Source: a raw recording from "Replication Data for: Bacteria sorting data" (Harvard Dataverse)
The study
Deterministic lateral displacement (DLD) uses a microfluidic pillar array to sort particles by effective size. Here Group A Streptococcus is carried by flow, left to right, through the authors' device 1. The species is non-motile, so movement is passive. Strain, flow rate and whether the bacteria were alive are not recorded; no stimulus is recorded.

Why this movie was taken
It is one of several short clips of passages along pillar rows; others show outlets and a reservoir. The authors cropped it to about two pillar rows, apparently in the section with the first critical diameter. Large fixed circles are pillars; small moving objects are inferred to be bacteria or clusters. Top: transmitted light (probably brightfield), unlabelled. Bottom: the same frames smoothed, with static background and pillar vibration subtracted; mid-grey is no change, dark and bright are optical contrast, and faint pillar outlines are artefacts. All 53 frames are shown, enlarged 2x, from a JPEG-compressed source; 40X by file name. Frame interval, duration and pixel size are unknown.

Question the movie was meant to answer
What path does a bacterium or cluster take relative to the pillar rows, and how is it oriented as it passes?

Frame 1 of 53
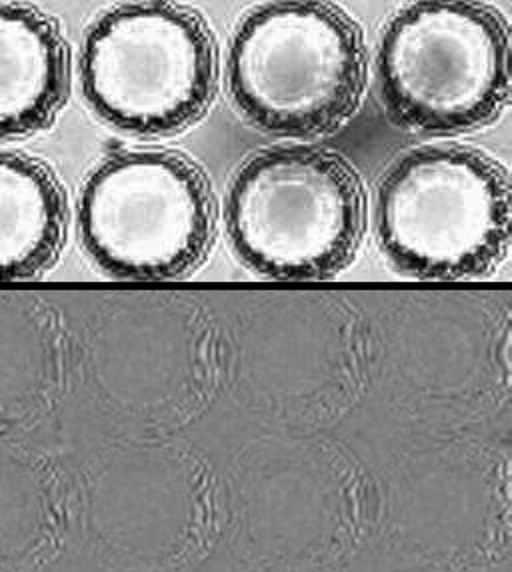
Group A Streptococcus is a non-motile coccus, typically just under a micrometre across. It divides in successive parallel planes, and daughters that stay joined at their septal walls form pairs and chains. A chain is therefore one cell wide but many cells long, so its effective size depends on how it lies in the flow. Here fluid carries bacteria between pillars that stand in for a sieve. In DLD generally, small particles follow the streamlines and periodically slip between pillars into the neighbouring lane, whereas particles above the critical diameter are bumped by each pillar and stay along the tilted row. Shear near the pillars can also turn a chain, so it may present its narrow width or something closer to its length. The movie asks which path a bacterium or cluster takes, and at what angle.

For now the lane between the two rows holds no clearly identifiable bacterium in transit. Two very faint marks in the first open pore, a dark spot toward the upper row and a smear toward the lower, could be cells far from focus. The dark speck at the upstream shoulder of a lower-row pillar has no counterpart after background subtraction, so it is stationary, perhaps an adherent cell or debris. A faint disturbance at the lane's upstream edge could be an arriving cell, but residual pillar edges make that uncertain. Chain length and viability cannot be judged here.

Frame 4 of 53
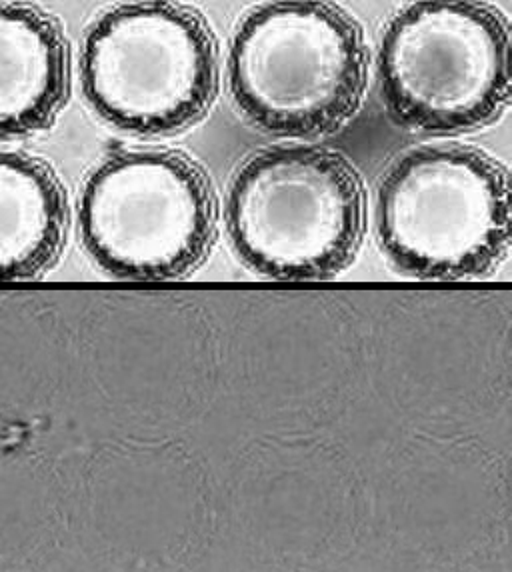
The flow is now carrying an object, probably a small cluster or folded chain of streptococci, through the gap between the first pillars of the two rows. It appears as a compact, uneven patch of several dark and bright spots, absent at the start and advancing downstream over the last two frames, which supports reading the earlier edge disturbance as its arrival. Single cocci are not resolved, and its rear may still be out of view, so cell number and total length remain open.

A narrower part leads, tilted toward the upper row. This may be a short chain end, which shear could align with the flow while the bulkier part follows. The object fills much of the narrow gap, so pillar contact is plausible, but no bump or lane change is visible yet. A fainter spot ahead seems to drift more slowly, perhaps a single cell or pair near the channel floor or ceiling, where flow is generally slower.

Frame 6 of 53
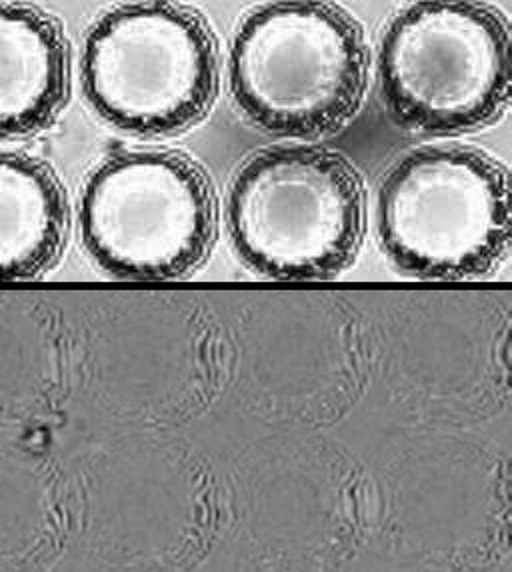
The flow has carried the streptococcal object out of the narrow gap into the wider pore between four pillars, and its rear is now in view. It is a compact body with a smaller lobe ahead of it, so a clump or folded chain with a short projecting end fits better than a long extended chain. The lobe now points more steeply toward the upper row. Streamlines spread and slow as they leave a constriction, which would compress an object along the flow and turn it crosswise; shear could add to this. The body also looks rounder, from rolling, refolding or a focus change.

The object keeps to the middle of the lane without visible sticking or a bump. The fainter spot ahead moves at roughly half its speed, and the distance between them is shrinking. Nearness to the floor or ceiling could explain this, but so could slower flow in the wider pore. The stronger ripples at pillar edges come from pillar vibration, not arriving cells.

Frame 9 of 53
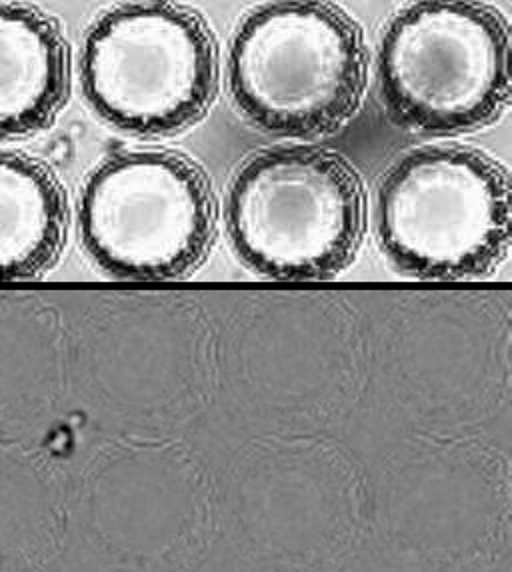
The flow is slowing the streptococcal cluster and turning it further crosswise as it moves into the open pore. Its bulky body advances less with each frame, as expected where streamlines spread, and gains on the slower leading lobe. Their separation hardly changes while the line joining them steepens, from about 40 to a little over 50 degrees to the flow. Linked cells pivoting as one unit would do this, but two neighbours on spreading streamlines could look much the same, because the body eases toward the lower row while the lobe keeps its height. The body is now longer across the lane than along it. Its bright centre and dark rim are probably a focus effect, so they do not show a hollow clump.

The fainter spot now matches the lobe's pace, but mainly because the lobe has slowed. When the spot passed the place the lobe has now reached, it moved about a quarter more slowly, so a position nearer the floor or ceiling, where flow is slower, remains likely. It is probably a separate cell or pair. The cluster shows no bump or lane change, and the next lower-row pillar still lies ahead.

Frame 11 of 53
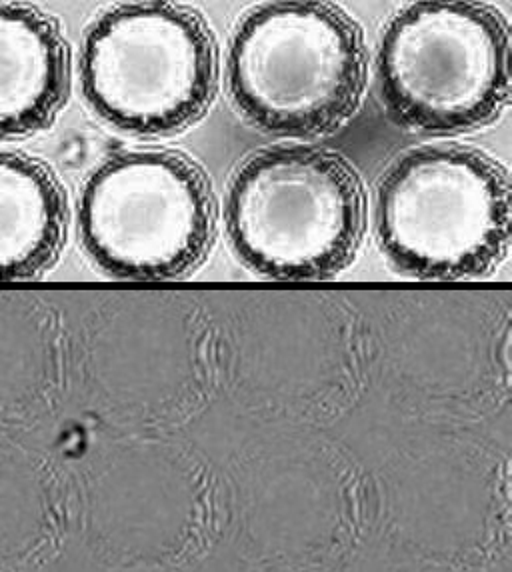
The flow has carried the streptococcal cluster into the middle of the pore between four pillars, and its crosswise pivot has nearly stopped. The leading lobe now travels at least as fast as the bulky body, leaving the line between them at about 50 degrees to the flow. Expanding flow probably drove the earlier turn. Near mid-pore, streamlines stop spreading and begin to converge, so that turning effect should fade before reversing. The steady separation still favours linked cells, although it does not prove a chain connection.

The lobe has become fainter while the body's dark rim looks less closed. Those cells may be tilting out of focus as the cluster rolls, so its true three-dimensional angle could differ from the projected one; cell loss is not shown.

The body has not shifted sideways. It lies slightly toward the lower row, with the next lower pillar's upstream shoulder and its stationary speck ahead. Contact there is possible, but no bump has occurred.

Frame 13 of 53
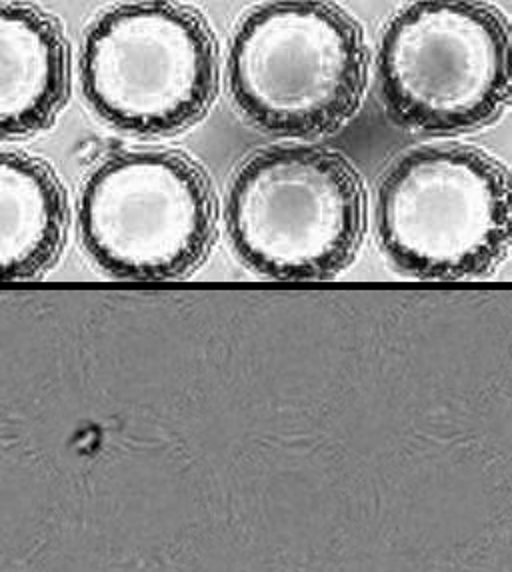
The flow is beginning to turn the streptococcal cluster back along the lane as it nears the next gap. Fluid speeds up and draws together at the entrance to a constriction, so the leading part is pulled ahead of the rear; this reverses the crosswise turn of the expanding pore, as the last note anticipated. The lobe advances roughly one and a half times as far as the bulky body, and the line joining them drops from about 45 to 50 degrees to roughly 30 degrees to the flow. The body also picks up some speed, and its bright centre now slants downstream toward the upper row.

The lobe and body separate slightly, which favours a flexible link over rigid pivoting, though rolling in depth or an unattached neighbour could do the same. The lobe is now so faint that its position is approximate.

The lobe is passing the stationary speck on its upper-row side, while the body has edged only slightly toward mid-lane. Streamline convergence is enough to explain that, and no bump is evident.

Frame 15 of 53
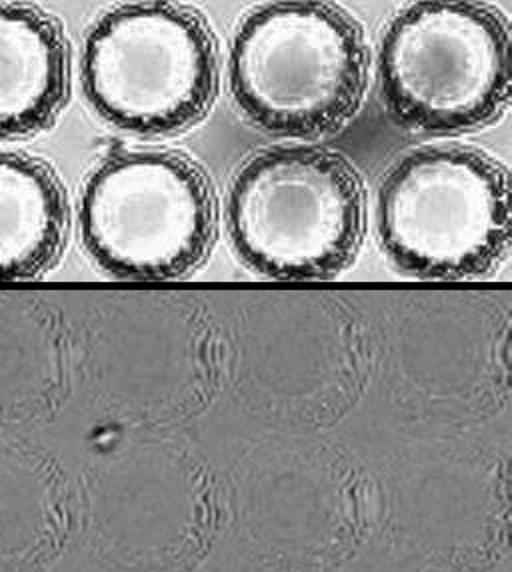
The flow carries the streptococcal cluster into the mouth of the next gap, where the converging stream draws it forward without pushing it sideways. The bulky body advances steadily, perhaps slightly faster in the second step, and keeps almost the same height in the lane. It has now drawn level with the upstream edge of the stationary speck and partly overlaps it in projection, yet it neither slows nor deflects. They may lie at different depths or just miss each other, so neither capture nor a bump is shown.

The body's curved dark rim has broken up, and its bright centre has become a streak slanting downstream toward the upper row. Rolling or refolding of the clump in the accelerating flow would fit, but changing focus or optical overlap with the speck could also alter the pattern.

The lobe is barely detectable beside the pillar-edge residue. It still seems to lead at a shallow angle, but whether it remains attached cannot be judged.

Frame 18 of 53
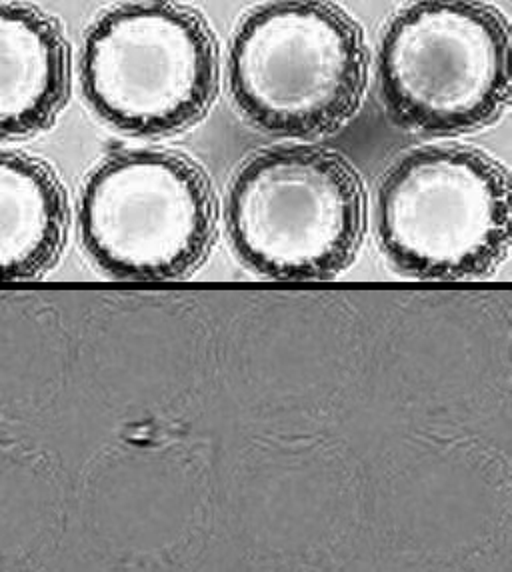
The flow draws the streptococcal cluster into the narrowest part of the second gap and brings its parts closer to the line of the lane. The bulky body keeps advancing in almost equal steps, at most slightly faster, and leaves the stationary speck behind unchanged. Had the body snagged, it should have slowed or pivoted around the contact, so capture by the speck is now unlikely, though a light touch can't be excluded.

The faint lobe is clearer again. It is already well past the narrowest point, in the widening stream ahead of the body, and about 10 to 15 degrees off the flow toward the upper row. It keeps a similar lead as both advance, which again fits a flexible link, but no connection is resolved. Converging, accelerating fluid probably stretched and aligned the pair.

The body is now longer along the lane and nearly spans the gap. Confinement or refolding could explain this, though its dark bands may partly come from overlap with pillar edges. It stays near mid-gap, with no bump or lane change.

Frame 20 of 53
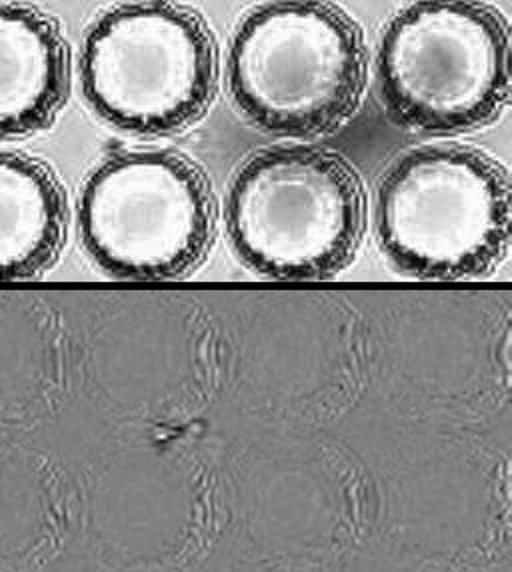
The flow has carried the streptococcal cluster through the narrowest part of the second gap, and it begins to compress lengthwise as the lane widens again. The leading lobe reaches the slowing, spreading stream first, so its steps shorten while the bulky body, just past the constriction, still moves faster. Their separation shrinks by about a sixth, and the line joining them tilts slightly toward the upper row at the end, probably an early repeat of the crosswise turn in the first pore.

A dark band now runs from the tapering body to the rounded lobe, the most direct sign yet of linked cells, though overlapping diffraction fringes could also bridge two close objects. The long dark bands along the body have gone on leaving the gap, which suggests that much of its apparent stretch came from overlap with pillar edges, though refolding remains possible.

The body holds its height in the lane, with no snag, bump or lane change visible.

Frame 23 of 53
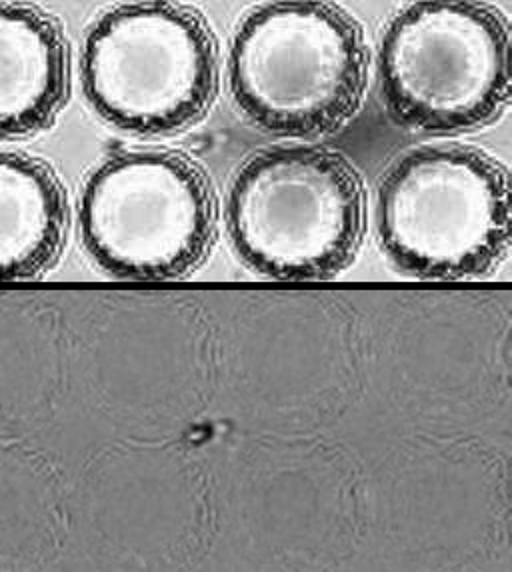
The streptococcal cluster shortens lengthwise as the widening stream beyond the second gap slows it. The bulky body covers almost twice the lobe's distance in the first step, closing their separation by about a quarter. The two then travel nearly together at roughly constant spacing, with shorter steps by the end. Spacing should level off once both are in the slow stream, whether they are linked or not; cells packing against the lobe, or a fully folded link, are other possibilities. The dark bridge has shortened into the body's leading edge, which fits folding but could also be merging diffraction fringes.

The crosswise turn is modest so far: the lobe remains only about 10 to 20 degrees off the flow, toward the upper row, well short of its tilt in the first pore. Entering this expansion better aligned probably gives the spreading flow less to rotate.

The body has come out of the gap more compact and nearer mid-lane, whereas in the first pore it lay toward the lower row. Its cross-lane width is roughly a quarter less, lost almost wholly on the lower-row side. Refolding or rolling could do this, and so could a slight push from the lower pillar: slow viscous flow alone should return a passive object to about the side it came from. No contact is visible, so a bump is possible but not shown.

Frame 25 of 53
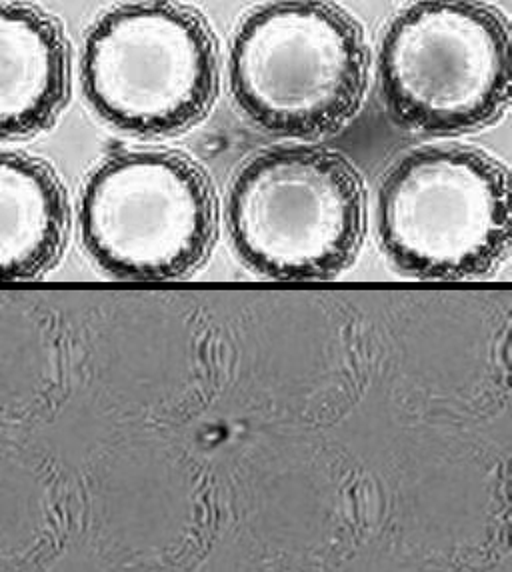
The streptococcal cluster drifts into the middle of the second pore at nearly constant speed, with little further folding or turning. Its body and leading lobe advance by almost equal steps, their spacing steady or very slightly wider, and the line joining them stays about 10 to 15 degrees off the flow. Streamlines have nearly finished spreading here, so little force is left to compress or rotate the cells. That could also explain why the folding stopped, so tight packing of cells is not required.

At a similar place in the first pore, the cluster lay at about 50 degrees. The same pillar geometry therefore does not impose one angle; orientation probably depends on how the cells entered the expansion and how the clump was folded.

The lobe is fading again and the body's bright centre is more open, perhaps from tilting or rolling in depth, though focus or uneven background could contribute. The body remains mid-lane, without a bump.

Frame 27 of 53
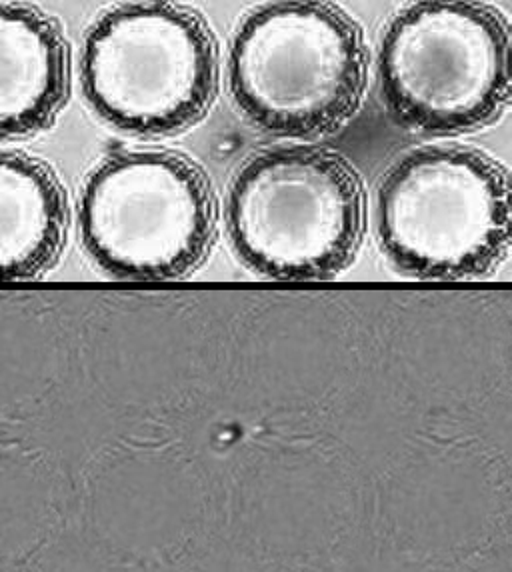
The flow begins to draw the streptococcal cluster out lengthwise as it leaves the middle of the second pore for the third gap. Converging fluid accelerates toward a constriction, so the leading lobe, which reaches the faster stream first, pulls ahead of the bulky body. The two advance more evenly in the first step, then the lobe moves clearly farther, widening their separation by roughly a fifth to a quarter overall. This reverses the shortening after the second gap and repeats the first pore's stretch, again fitting a flexible link. Unattached neighbours would separate in the same way, and no bridge is resolved now.

The line joining them stays about 10 to 15 degrees off the flow, perhaps slightly shallower by the end. Already nearly aligned, the cells leave the converging stream little rotation to correct.

The body's bright centre has become smaller and more intense while its rim pales. The lane darkens here, and in another clip of this field a different object begins the same change at the same place, so uneven illumination is the likelier cause than rolling. The body keeps its height in the lane, with no visible bump. The lobe lies near pillar-edge residue, so its exact lead is uncertain.

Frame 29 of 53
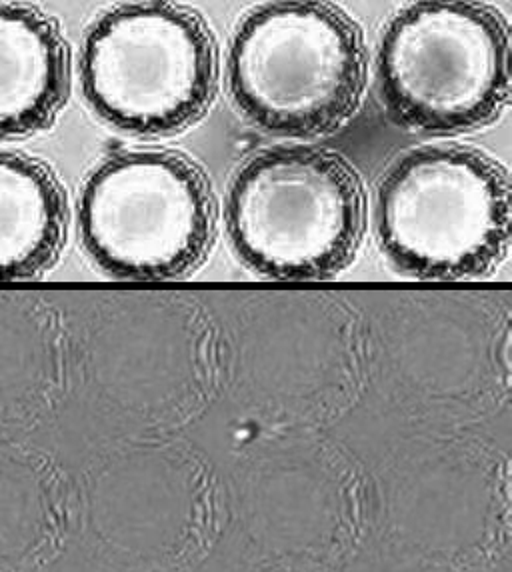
The converging stream now speeds up the bulky body of the streptococcal cluster as it enters the mouth of the third gap. Its second step is a little longer than its first, as expected when fluid is squeezed toward a constriction and the rear cells reach the faster stream that the lobe met earlier. The lobe pulls slightly farther ahead in the first step, then becomes a faint smear amid pillar-edge residue, so whether the stretch continues cannot be judged. Where it can be followed, it still leads at roughly 10 degrees to the flow, toward the upper row.

The body loses most of the dark rim around its rear, leaving a bright rear part and a dark leading edge facing the upper row. It is entering the shaded part of the lane, where a different object in another clip of this field also turns from dark to bright, first at its rear. The change therefore reports illumination more than any rolling of the clump. The body keeps nearly the same height, approaching mid-gap without visible slowing or a bump.

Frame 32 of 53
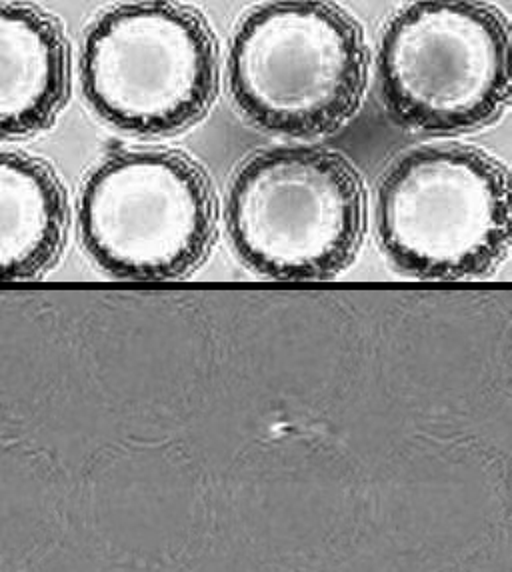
The converging stream draws the streptococcal cluster into the third gap and brings its parts almost into line with the flow. The bulky body advances in two even steps and then a step about half as long again, reaching just upstream of the narrowest point, where fluid should be fastest. The lobe reappears from the pillar-edge residue and has already passed that point. Their separation first widens by roughly a fifth, then appears to shrink in the last step, as expected if the lobe enters slowing flow while the body still accelerates. The lobe is diffuse, so that shrinkage is tentative.

The line joining them flattens from about 10 degrees to within a few degrees of the flow. The body's dark leading edge swings from facing the upper row to facing downstream as its outline narrows. Alignment could contribute, but the shaded lane is turning the whole body brighter and pillar edges overlap it, so its shape is hard to read here. A slight drift toward the upper row fits streamline convergence; no snag, bump or lane change is visible.

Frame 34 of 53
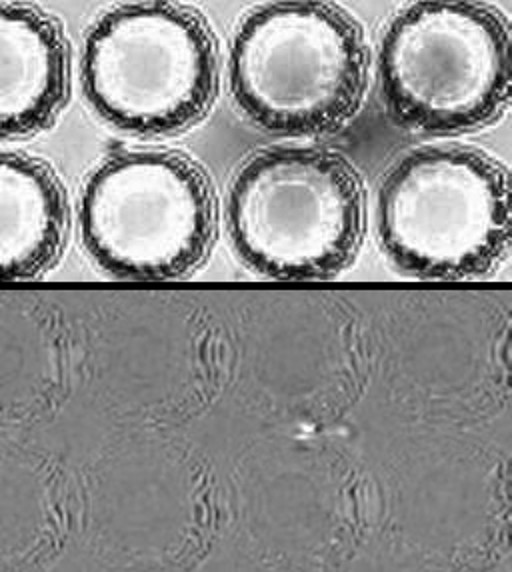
The flow carries the streptococcal cluster through the narrowest part of the third gap, where squeezing fluid holds its parts in line with the lane. The bulky body crosses that point in two long, nearly equal steps. The lobe, clearer again and now entering the widening stream, moves no faster than the body, so their separation stays steady and then shortens slightly, by roughly a tenth at most. That continues the tentative shortening seen earlier and resembles the start of compression after the second gap. Body and lobe lie within a few degrees of the flow, with a faint bridge between them that supports linkage without proving it.

The body draws out into two bright lengthwise streaks, which then become staggered, the upper-row one ahead. These could be side-by-side strands of a folded chain shearing or rolling, but similar banding in the second gap makes pillar-edge overlap a strong alternative. The cluster stays near mid-gap without a visible snag, bump or lane change.

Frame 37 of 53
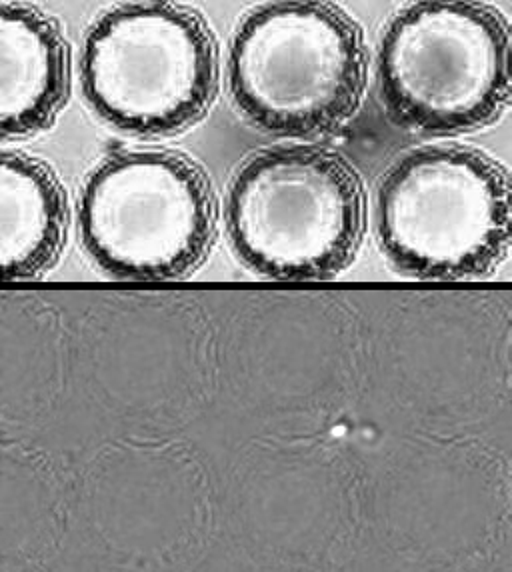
The slowing, spreading stream beyond the third gap compresses the streptococcal cluster lengthwise, as it did after the second gap. The bulky body, still nearer the fast constriction, takes longer steps than the leading lobe at first. As the body also leaves the gap its steps shorten and nearly match the lobe's, so their separation shrinks by about a fifth and then almost levels off. This repeated shortening and stretching suits a flexible link, but separate neighbours in the same flow would behave similarly, and the faint bridge is no longer clear.

The two lengthwise streaks merge into one compact bright body as it clears the pillar edges. That favours edge overlap over side-by-side chain strands, although refolding could contribute.

The lobe now lies roughly 5 degrees toward the lower row, opposite its earlier tilt. The change is small and depends on where the body's centre is placed, so a true flip is tentative. The cluster stays mid-lane without a visible bump.

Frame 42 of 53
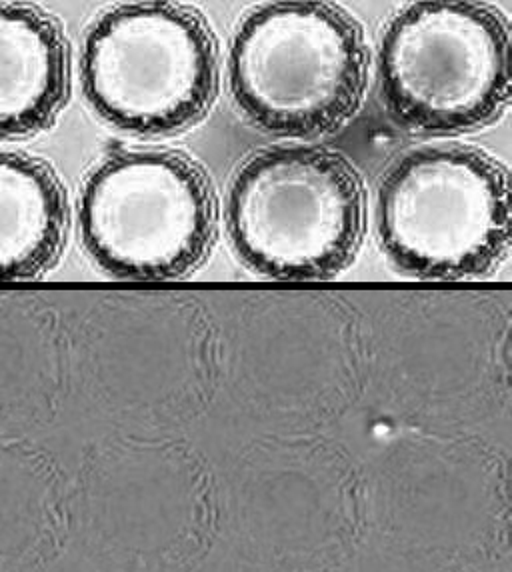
The flow carries the streptococcal cluster through the middle of the third pore and begins to draw it out toward the next gap. Body and lobe first move together at constant spacing, where streamlines neither spread nor converge much. The lobe then takes longer steps while the body barely speeds up, widening their separation by about 15%. This is the third repeat of the shorten-and-stretch cycle, so flow rather than any cell activity probably sets it.

The lobe's slight tilt toward the lower row fades to nearly zero, so the earlier possible flip was small and did not grow. Mid-pore angle has gone from about 50 degrees to 10–15 and now to within 5. Spreading flow amplifies an existing tilt, so a cluster entering almost aligned gets little turning.

The body's dark edge shifts to face the upper row and the lobe thins to a faint streak. Rolling or a focus change could do this, but this pore is the shaded part of the lane, so optics and cell arrangement cannot be told apart. The cluster keeps its height, with no visible bump or lane change.

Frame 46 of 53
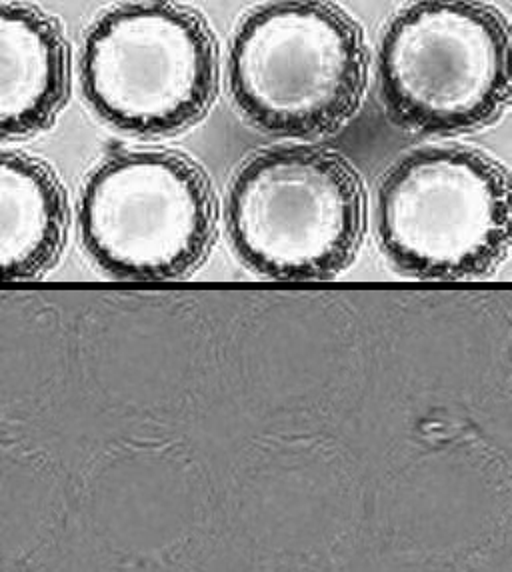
The converging stream speeds the streptococcal cluster into the fourth gap and brings its bulky body almost to the narrowest point. Its first two steps are equal, then they lengthen until the last is nearly half as long again, matching the approach to the third gap. A surface-adherent cell would be expected to slow or pivot here, so steady acceleration again favours passive carriage.

The body's bright centre flattens along the lane, then breaks into weaker lengthwise bands as the body leaves the shaded part of the lane. Alignment or rolling may contribute, but similar banding vanished after the previous gaps, so overlap with pillar edges and the changing illumination are the likelier main causes.

The lobe is lost early among edge residue, making the stretch reported in the last note less secure. Diffuse structure ahead may be the lobe reappearing nearly in line with the flow, but neither attachment nor spacing can be judged. The body drifts slightly toward the upper row, as before the third gap, without visible snagging or a lane change.

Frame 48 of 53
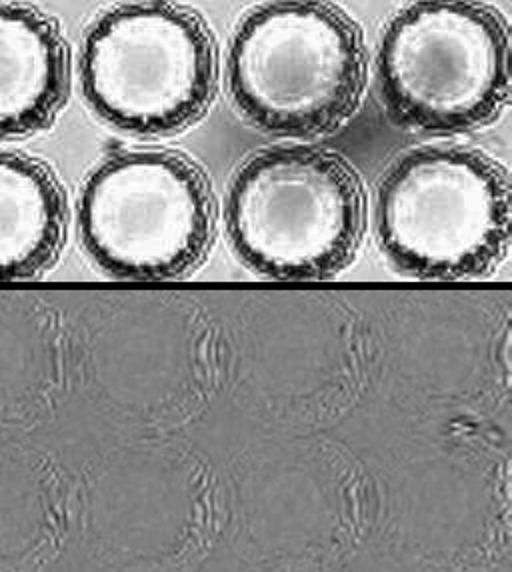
The flow carries the streptococcal cluster through the narrowest part of the fourth gap, and its leading lobe begins to swing toward the lower row as the stream widens. The diffuse structure ahead of the body sharpens into a compact spot, supporting its reading as the lobe. Their separation stays steady, then shrinks by about a tenth as the bulky body takes a longer step while the lobe keeps its pace. That is the fourth onset of lengthwise compression beyond a constriction.

The line joining them tilts from near zero to a little over 10 degrees. This strengthens the earlier tentative flip toward the lower row, opposite the tilt in the first two pores. Spreading flow can amplify a small tilt of either sign, so a slight offset or roll inside the gap probably sets its direction.

The body's paired bright streaks break into short spots with a dark leading edge, perhaps from rolling as well as lessening pillar-edge overlap. It holds its height without visible snagging or a bump.

